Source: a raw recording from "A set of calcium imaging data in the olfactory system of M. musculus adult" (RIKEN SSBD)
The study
Two-photon GCaMP imaging in living mice of olfactory sensory neurons, their axon terminals in glomeruli, and mitral/tufted (M/T) cells, comparing activity during nasal airflow and during odors at several dilutions.

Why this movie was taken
It is one of many trials, made as narrow fast strips to follow single sniff cycles; it was not chosen for what it shows. The mouse is tracheotomized, with artificial sniffing, one cycle per 0.6 s (inferred). M/T cells carry GCaMP3 (brighter when calcium rises); that these are dendrites in glomeruli is inferred. Odor: valeraldehyde 1:100 (from the file label), 12 s exposure; onset near 55 s is inferred, so the end would be near 67 s. Both panels show the same 461 x 24 µm strip, 0.66 µm per displayed pixel (enlarged 3x). Top: fluorescence. Bottom: dF/F against the 48-53 s mean; black no change, red +30%, yellow +80%, white +150% or more, blue -25%, cyan -50%. 271 frames, 0.103 s apart, each the mean of 3 scans, cover 48.0-75.9 s of 81 s. The dF/F is blurred (4 µm); detector offset, motion and bleaching are uncorrected. No breathing or stimulus trace exists.

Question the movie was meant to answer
Does M/T cell calcium change with odor or sniffing, and if so where, when and in which direction?

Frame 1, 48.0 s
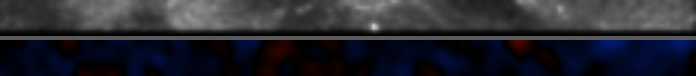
Mitral and tufted (M/T) cells, the output neurons of the olfactory bulb, are being watched through GCaMP3. Each typically sends one apical dendrite into a single glomerulus, where axons of sensory neurons sharing one odorant receptor release glutamate onto its tuft. Depolarization and spikes admit calcium there, while periglomerular and granule cell inhibition can push activity below rest. Airflow can also drive this pathway without odor, since some sensory neurons are mechanosensitive. The experiment will test whether valeraldehyde excites or suppresses these cells, and whether their calcium follows the 0.6 s sniff; about six frames per cycle could show this, though GCaMP3's slow decay will blunt it.

The M/T cells are now in their pre-odor state, about 7 s before the inferred onset. Resting GCaMP3 fluorescence is uneven: broad patches tens of micrometres wide, separated by dimmer zones, fit dendritic tufts in neighbouring glomeruli, and a compact bright spot near mid-strip may be a process seen end-on. dF/F shows only weak, scattered departures in both directions, slightly low toward one end, so no glomerulus-sized patch is clearly active. Because this frame lies within the baseline window, near-zero dF/F means typical resting calcium, not silence; one frame cannot reveal sniff locking.

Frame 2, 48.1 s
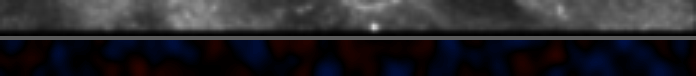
The M/T cells stay at resting calcium. The mid-strip and far-end patches each edge up by about 3% over this 0.1 s, but that is only two to four times the frame-to-frame flicker of such patches, too little to call a calcium event. The smaller departures in dF/F have rearranged: the strongest positive spots of the previous frame have faded and weak ones have appeared elsewhere, without following the outlines of the putative tufts. GCaMP3 typically takes several hundred milliseconds to release calcium and dim, so positive spots that vanish within one frame are more likely photon noise or slight tissue movement than dendritic calcium transients. The slightly low end noted earlier has also mostly returned to baseline, so it should not be read as suppression of those cells.

The resting pattern of broad patches and the compact bright spot is unchanged, so the same dendrites probably remain in focus. The interval spans only about a sixth of the inferred sniff cycle, too little to tell whether airflow modulates these cells.

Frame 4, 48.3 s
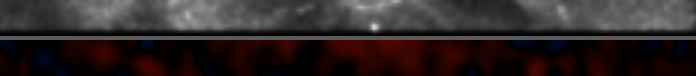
The M/T dendrites in one mid-strip patch may be admitting a little calcium, well before odor. Around the compact bright spot and the curved bright process beside it, GCaMP3 rises weakly, to well under +30%, over a zone about 65 µm wide, roughly the size of a glomerulus. The rise appears within 0.1 s and holds into the next frame. That spread and persistence fit a shared dendritic signal better than the earlier scattered noise, which vanished between frames.

If real, the likely cause is airflow: mechanosensitive sensory axons, or ongoing glomerular input, would depolarize the tufts within a sniff cycle. However, most of the strip also drifts slightly positive, and suppressed patches become sparse, so a small tissue movement in depth, perhaps from pulse or breathing, could brighten everything together. The resting pattern stays in place, arguing against a large sideways shift. Sniff locking would require this patch to fall and rise again about 0.6 s later.

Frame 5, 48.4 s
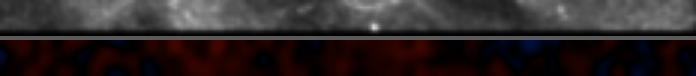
The M/T cells remain near resting calcium, and the mid-strip patch has begun to lose its small rise. It averages about +4%, down from nearly +7% at 48.3 s, and looks paler and broken up. A small calcium transient would fade this way as GCaMP3 releases calcium, and the remaining signal is still about three times the patch's frame-to-frame flicker, so a weak airflow response stays possible.

A neighbouring bright patch, probably another glomerular tuft, is now weakly positive too, at about +5%. Shared airflow drive could raise both tufts at slightly different times, but a slight shift in depth would explain it equally well. The negative spots reappear mainly in and beside the dim zone beyond the mid-strip patch, where low resting fluorescence exaggerates dF/F noise, so they are not good evidence of inhibition. Less than one inferred sniff cycle has passed, so locking remains untested.

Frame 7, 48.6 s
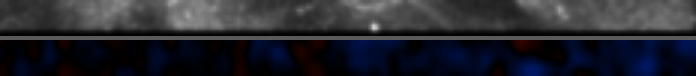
The faint pre-odor rise in the M/T dendrites has reversed into a weak dip across much of the strip. The mid-strip patch goes from about +4% to -3% within about 0.1 s and stays low. The baseline is itself an average over many sniffs, so a small repeated calcium signal would swing below it without any inhibition; the quick fall therefore neither requires suppression nor rules out a weak calcium signal. The neighbouring bright tuft stays faintly positive about a frame longer before fading, too short a lag to interpret from one swing.

The dip spans several putative glomeruli and the dim zone between them, which fits a small shift in depth or a weak drive shared by many tufts better than periglomerular or granule cell inhibition confined to particular ones. Airflow could modulate all of them weakly: high near 48.3 s and low now is about half an inferred sniff cycle. Sniff locking, or breathing movement at the same rate, predicts another rise near 48.9 s.

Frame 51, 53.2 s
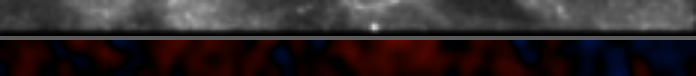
The M/T cells hold a steady average level before odor, but calcium in the mid-strip dendrites is probably rippling with airflow. Since 48.6 s the mid-strip patch has risen and fallen eight times, about 0.6 s apart, swinging by roughly 4-5% either side of its mean. In the last cycle it falls to -5% at 52.8 s and climbs to +7% by 53.2 s. That spacing matches the inferred sniff. Near-end tissue ripples in step at about half the size, while the neighbouring bright tuft and the far tuft barely take part, so a change in overall brightness cannot be the whole story.

Airflow probably excites some sensory axons mechanically, pulsing glutamate onto these tufts; in rats, deodorized air through the nose gives some M/T cells a respiration-locked rhythm [PMC3027679]. Sideways movement is too small to explain the ripple, since the strip shifts by only about 0.1 µm. Rocking in depth with each artificial breath could still produce the same rhythm. Eight regular cycles make a sniff-rate rhythm convincing, but not its neural origin.

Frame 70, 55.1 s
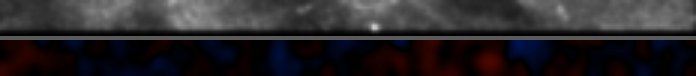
The M/T cells show no odor response at the inferred valeraldehyde onset, and the pre-odor ripple simply continues. Dendrites in the mid-strip patch peak near 53.7, 54.3 and 54.9 s, with troughs between, the deepest about -6% at 54.0 and 54.6 s. They are fading again by 55.1 s. The neighbouring bright tuft again barely dips, and the far-end tufts stay within about 2% of rest. Three more cycles at the same spacing strengthen the case for a breathing-linked rhythm, probably from mechanosensitive input to some glomeruli.

Movement in depth remains a rival: the positive phase spreads into the dim zone beyond mid-strip, and the edge between that zone and the next bright tissue flips from positive to negative within 0.1 s at 55.0-55.1 s, as a slight displacement would produce.

The missing odor response says little yet, since odor delivery, receptor transduction and GCaMP3's rise probably need several hundred milliseconds more, and the onset time itself is inferred.

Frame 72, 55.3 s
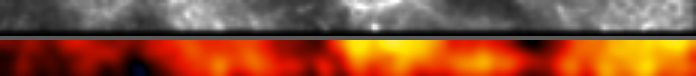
The M/T dendrites have been strongly excited, the first unmistakable calcium event. Tufts in the mid-strip patch lead, averaging about +33% by 55.2 s, when the adjoining dim zone is up about 20%, the far tuft only about 10% and the neighbouring bright tuft about 5%. By 55.3 s mid-strip averages about +65%, locally more than +80%, the far tuft beyond the dim zone has caught up at nearly +70%, and the neighbouring bright tuft follows at about +40%. The resting outlines stay put, and two small gaps remain near baseline, so movement cannot explain a rise this large.

The rise begins where the next small ripple was due, about 0.6 s after the last upstroke, so valeraldehyde probably arrived with one inhalation. It would make sensory axons release glutamate, depolarizing the tufts and opening calcium channels. The lead of about 0.1 s, a single frame, probably reflects more sensitive receptors or stronger input at mid-strip. The rise in the dim zone may be partly out-of-focus light, exaggerated by low resting fluorescence.

I expected several hundred milliseconds of delay at 55.1 s; this rise suggests the odor reached the nose earlier than the inferred onset implied, or acted faster.

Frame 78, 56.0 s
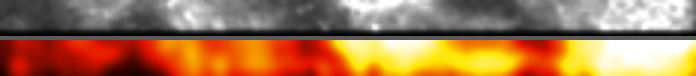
The M/T cells are now diverging glomerulus by glomerulus, and the odor response appears to follow the sniff. Every responsive tuft climbs until about 55.5 s. Mid-strip and far-end tufts then hold well above +80%, sag slightly, and rise again from 55.8-55.9 s, locally reaching +150% or more. This second rise starts about 0.6-0.7 s after the first, as expected if the next inhalation brought fresh valeraldehyde and another glutamate pulse, adding to calcium not yet cleared. One repeat cannot prove locking.

The neighbouring bright tuft instead peaks at about +80-85%, then falls steadily to about +50-55% by 56.0 s and has not yet turned upward. A later response to each inhalation, weaker renewed input, receptor adaptation or periglomerular inhibition could each explain this; GCaMP3 decay alone suffices for the fall. Opposite trends in fixed outlines argue against movement.

The far tuft now exceeds mid-strip, at about +145% against +110%, so mid-strip's earlier lead need not mean stronger input, as I suggested at 55.3 s.

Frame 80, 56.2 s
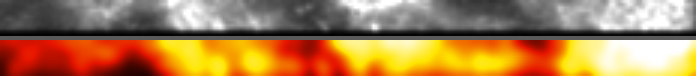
The M/T tuft beside mid-strip has now been re-excited. Its GCaMP3 signal climbs steadily from about +50-55% to about +80%, close to its first peak near 55.5 s and roughly one inferred sniff later. Weaker tissue toward the near end also rises modestly, while the small wedge between them stays near baseline, arguing against a general brightening.

Mid-strip is already slipping slightly from its maximum, while the far tuft holds near or above +150%, where the display saturates and could hide further change. This tuft therefore rises again about 0.1-0.2 s after mid-strip, repeating its later response to the first rise. A second inhalation of valeraldehyde probably drove each glomerulus with its own delay, perhaps set by receptor sensitivity or local inhibition. The recovery weakens lasting receptor adaptation as the cause of the earlier fall; two cycles support sniff locking without proving it.

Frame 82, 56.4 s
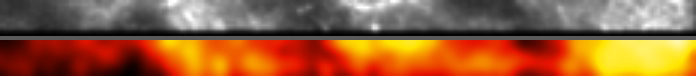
The M/T cells are clearing calcium between odor pulses. Every responsive tuft dims together, and all but the near-end tissue stay well above rest. Mid-strip and the far tuft are already falling by 56.3 s, and the far tuft drops from at or above +150% to about +100%. The tuft beside mid-strip holds near its peak until 56.3 s and only then slips to roughly +60-70%, so its lag of about 0.1 s appears on the way down as well as up.

Sensory axon glutamate release probably wanes after each inhalation, letting calcium be pumped out while GCaMP3 releases its own. A loss of about a third in 0.2 s fits that decay without requiring inhibition. The weaker near-end tissue falls proportionally faster, to about +10-20%, perhaps because less calcium had built up or because periglomerular cells curb it, though noise matters more there.

The resting outlines stay fixed. If sniffing paces this, mid-strip and the far tuft should rise again near 56.5-56.6 s.

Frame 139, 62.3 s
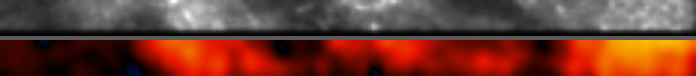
The M/T cells are still pulsed by every sniff while valeraldehyde should still be flowing, but on a much lower sustained level. Averaged over a full sniff, mid-strip tufts have dropped from about +90% in the first second to about +30%, the far tuft from about +125% to near +55%, and the tuft beside mid-strip from about +65% to near +35%. Near-end tissue is back within a few percent of rest.

The pulses themselves have hardly shrunk: the far tuft falls to about +40% at 61.8 s, climbs to +80% by 62.1 s and is falling again, still a swing of about 40%. Mid-strip still swings by about 25%, and its neighbour, by 20-25%, bottoming and peaking about 0.1 s later. Locking near the 0.6 s sniff rate through this interval is now convincing.

Each inhalation therefore still delivers a similar calcium pulse, while a sustained component has faded. Partial sensory adaptation, or presynaptic inhibition of axon terminals, probably lowers the glutamate that persists between pulses; indicator saturation may also have compressed the earliest ones. Bleaching alone would not explain such unequal losses. The compact spot dips to or below baseline at the pulse lows, perhaps through slight focus drift.

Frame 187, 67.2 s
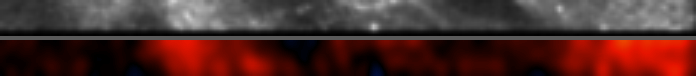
The M/T cells are still driven by individual sniffs about 12 s after the inferred odor onset, with pulses nearly as large as at 62.3 s. Mid-strip tufts climb from about +12% at 66.6 s to about +37% by 66.8 s, locally above +50%, then fall to about +7% by 67.2 s. The far tuft swings from about +35% to +72%, and its average over a sniff is the same as at 62 s, so the low values now are mostly sniff phase. Only mid-strip and the tuft beside it have sagged a little further.

The tuft beside mid-strip stays flat or dims as mid-strip rises, then peaks near +40% at about 67.0 s. Averaged over many pulses its lag stays close to 0.14 s, and these opposing trends argue against movement. Sensory axons in its glomerulus probably respond later in each inhalation, or local inhibition delays its output; in other mouse work, glutamate transients onto M/T dendrites also begin at different times in different glomeruli [PMC8059884].

Adaptation seems to have nearly levelled off. The low at 67.2 s is slightly below the +10-12% lows of preceding cycles, but, though near the inferred odor end, it cannot show offset; a missing or smaller rise near 67.3-67.5 s would.

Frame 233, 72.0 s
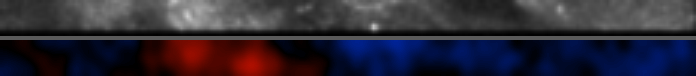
The M/T cells have lost the strong odor drive everywhere except in the tuft beside mid-strip, which stays active for seconds. The pulse that peaks at 66.8-66.9 s is the last in mid-strip and the far tuft: the rise due near 67.4 s is missing, and calcium decays with a time constant of roughly 0.3-0.4 s. Mid-strip crosses baseline by 67.6 s and settles about 9% below it; the far tuft reaches rest by 67.9 s and slides slowly to about -7%.

The tuft beside mid-strip instead climbs from about +20% to +40% at 68.5 s and again at 69.6 s, then declines to about +14% by 72.0 s. It keeps pulsing at about the sniff rate, but about 0.2 s later in each cycle than during odor and nearly opposite to the faint mid-strip ripple, which argues against movement. GCaMP3's decay is far too fast to explain this. Residual valeraldehyde probably still drives sensitive receptors, more slowly at low concentration, or release from inhibition frees these cells; slow returns after odor offset are known for glutamate input to M/T dendrites [PMC8059884].

The undershoot could be granule or periglomerular inhibition outlasting the odor, or airflow drive weakened by adaptation. However, it also spans the dim zone and the compact spot, so focus drift may contribute.

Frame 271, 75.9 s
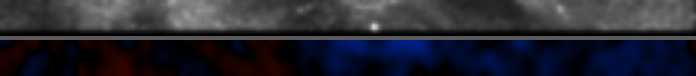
The M/T cells have now shed the last of the odor excitation. The tuft beside mid-strip, about +14% at 72.0 s, gives one more small hump near 72.7 s and stays within about 6% of rest from 73.0 s; its border toward mid-strip lingers slightly longer. Its late activity was therefore temporary, as expected if residual valeraldehyde cleared from sensitive receptors or persistent M/T firing stopped; the frames cannot separate these.

Mid-strip, the dim zone and the far tuft average roughly 5-8% below baseline throughout, about 9 s after the inferred odor end. Uniform bleaching fits poorly, because the tuft beside mid-strip and near-end tissue have not dropped as far and no decline was seen before odor. Lasting granule or periglomerular inhibition, or weaker airflow drive from adapted sensory axons, could lower these M/T cells. However, the deficit crosses glomerular borders, so local focus drift remains possible.

The small ripple has not gone. Mid-strip still rises and falls about 3% either side of its lowered level every 0.6 s, with nearly the timing it had before odor, and near-end tissue follows weakly. Airflow alone therefore probably still modulates these cells slightly, unless breathing moves the tissue in depth.

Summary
Sensory axons release glutamate onto mitral/tufted (M/T) dendrites in glomeruli; depolarization admits calcium, which GCaMP3 reports. Before odor (48.0-55.1 s), these putative tufts held a steady mean, but mid-strip rippled by about 4-5% every 0.6 s. Valeraldehyde probably then excited them, starting where the next ripple was due: mid-strip tufts led at 55.2 s, and the far tuft caught up by 55.3 s. Calcium built over the first two sniffs, locally reaching +150% or more near 56.0-56.2 s. The sustained level then fell, mostly within about 3 s, while pulses 0.60 s apart persisted at nearly constant size until about 67 s. Each inhalation probably renewed glutamate release, while adaptation or presynaptic inhibition lowered the level between pulses. The last pulse of mid-strip and the far tuft peaks at 66.8-66.9 s, matching the inferred odor end, and the far tuft's calcium reaches rest about 1 s later. The tuft beside mid-strip instead rose again to about +40% at 68.5-69.6 s, still pulsing, and was within a few percent of rest soon after 73 s. Mid-strip and the far tuft sat 5-10% below baseline.

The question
Partly answered. M/T calcium clearly rises with odor, from about 55.2 to 67 s, strongest in mid-strip and far tufts and weaker toward the near end. Pulses at 0.60 s make sniff-paced modulation during odor convincing, although phase cannot be assigned without a breathing trace. Opposing trends between tufts near 66.8 s argue against movement as the cause. A small sniff-rate ripple also exists without odor, before and after it, largest in mid-strip and nearly in phase with that patch's odor pulses; three repeat trials show it too. Sideways movement is too small to cause it, but movement in depth is not excluded, so a neural response to airflow is probable rather than proven. No convincing suppression appeared during odor; afterwards mid-strip and far tufts fell below baseline, in this and three repeat trials, for an unsettled reason. None of these trials is a clean-air control.

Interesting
1. The tuft beside mid-strip peaked about 0.14 s after mid-strip throughout odor, then stayed active for 5-6 s afterwards with its pulses shifted about 0.2 s later still. Repeat trials show the same, more strongly. Residual dilute odor acting on sensitive receptors, or release from inhibition, may explain it. Sure of the pattern, not of the cause. Test: image sensory axon terminals in the same glomeruli with a sniff trace, vary odor washout, then block inhibition.

2. Sustained calcium and sniff pulses adapted differently: by 62 s the sniff-averaged level had fallen by about half to two thirds, most in mid-strip, yet pulse height was almost unchanged. Receptor adaptation or presynaptic inhibition may act mainly on tonic release. Moderately sure; indicator and display saturation hide early peaks. Test: compare terminals and M/T cells across dilutions, with GABA-B blockade.

3. Mid-strip and the far tuft fell below baseline after odor; mid-strip within 1 s, the far tuft slowly after about 68 s. Recurrence across trials, sparing the tuft beside mid-strip, makes random focus drift less likely and favours outlasting inhibition or adapted airflow drive. Low to moderate confidence. Test: repeat with a calcium-insensitive reference marker, blank-odor trials and airflow stopped after odor.

